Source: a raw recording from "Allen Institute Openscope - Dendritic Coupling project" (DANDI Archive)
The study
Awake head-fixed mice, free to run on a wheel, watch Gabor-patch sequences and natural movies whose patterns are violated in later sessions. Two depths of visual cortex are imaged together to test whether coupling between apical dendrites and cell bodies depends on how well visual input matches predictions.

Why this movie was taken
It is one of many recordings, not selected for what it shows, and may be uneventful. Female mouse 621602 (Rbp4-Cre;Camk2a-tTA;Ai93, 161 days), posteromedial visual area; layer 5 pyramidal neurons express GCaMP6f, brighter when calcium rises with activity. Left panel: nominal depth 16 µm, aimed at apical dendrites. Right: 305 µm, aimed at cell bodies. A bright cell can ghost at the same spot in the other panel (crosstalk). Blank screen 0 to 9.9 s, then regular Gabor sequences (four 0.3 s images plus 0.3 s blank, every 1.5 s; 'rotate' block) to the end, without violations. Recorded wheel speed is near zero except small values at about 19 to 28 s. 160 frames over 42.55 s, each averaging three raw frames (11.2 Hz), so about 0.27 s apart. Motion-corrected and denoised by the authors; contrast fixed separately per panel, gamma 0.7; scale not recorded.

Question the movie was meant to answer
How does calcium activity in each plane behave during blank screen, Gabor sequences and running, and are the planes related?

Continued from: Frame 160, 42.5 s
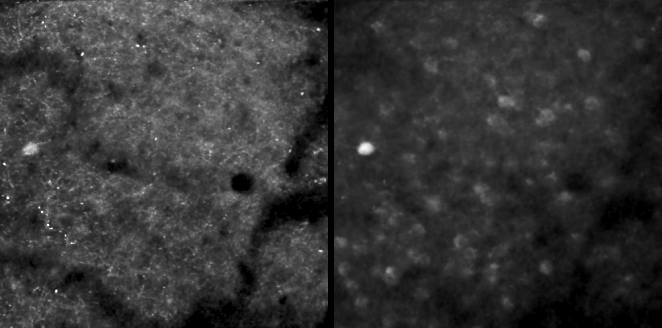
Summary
Layer 5 pyramidal neurons integrate input at deep somata and in superficial apical tufts; back-propagating spikes, dendritic calcium spikes and synaptic currents can all raise tuft calcium. Here, somata mostly fired sparsely and in turn, each transient usually fading within one to a few seconds. This began before the blank screen (0 to 9.9 s) ended and continued through the Gabors. Activity changed most around the slight wheel movement: from about 19 to 25.5 s somatic and tuft events came roughly twice as often as elsewhere or more, at least eight somata rose between 22.7 and 23.8 s, and the diffuse signal between cells climbed in both planes to a peak at 25.2 s, then fell within a second to below its usual level.

Thin tuft segments lit up as separate episodes: at 6.7 s beside a bursting soma, at 20.3 s, at 24.1 to 25.7 s in a corner branch, at 26.2 to 26.8 s in a forked branch near the round vessel, and at 31.0 to 31.6 s in a long branch, in step with the second of two bursts of the brightest soma. One short segment fired twice with the same lower soma, at 38.0 to 38.3 and 40.4 to 40.7 s. A beaded chain appeared at about 38.3 s and was still brightening at the end.

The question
The movie answers partly. Both planes were active in every condition. Gabor onset brought no rise in activity (compare 8.3 and 12.0 s), and somatic rises were spread evenly over the 1.5 s cycle; small single-cell responses could still be missed. Around the wheel movement both planes became more active together (compare 16.9, 24.9 and 27.8 s). This is one bout, the peak came about two seconds after the fastest movement, and focus or blood absorption may add to the diffuse signal, so running or arousal as the cause is a guess.

The planes are related in time, but part of that is crosstalk, as at 35.9 s. The best candidate pairs are the segment and soma that fired together twice (38.0 and 40.7 s), then the events at 6.7, 20.3 and 31.0 s. The two segments lit at 38.8 to 39.9 s are a weak match to the upper soma, because they were also active at 23 to 25 s while it was silent. No trunk is traced, so shared input fits too. Without violations, effects of predictability cannot be judged.

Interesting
1. The segment that fired twice with the lower soma stayed dark at that soma's weaker rises at 25.2 and 32.1 s. In V1 layer 5 neurons about 40% of somatic events fade before the distal tuft, mainly small ones, while few tuft events lack a somatic partner (PMC6974354), so this may be one cell whose tuft joins only in strong bursts. The timing is clear, the shared cell a guess. Sparse labelling with a traced trunk would test it.

2. The signal between cells rose by roughly a fifth in both planes and dropped abruptly near 25.5 s. It could be a surge of shared dendritic and axonal calcium, or tissue movement and blood absorption, which also change GFP brightness during locomotion (PMC12119086). I am confident of the change, unsure of the cause. A calcium-insensitive red marker imaged alongside would decide.

3. One soma stayed far brighter than all others, yet declined over the first seconds, burst at 24.9 to 25.4 s and fired again from 30 s. High expression, tonic firing or poor calcium handling are possible. The fluctuation is certain, the cause is not; targeted electrical recording with a calcium-independent expression marker could separate these.

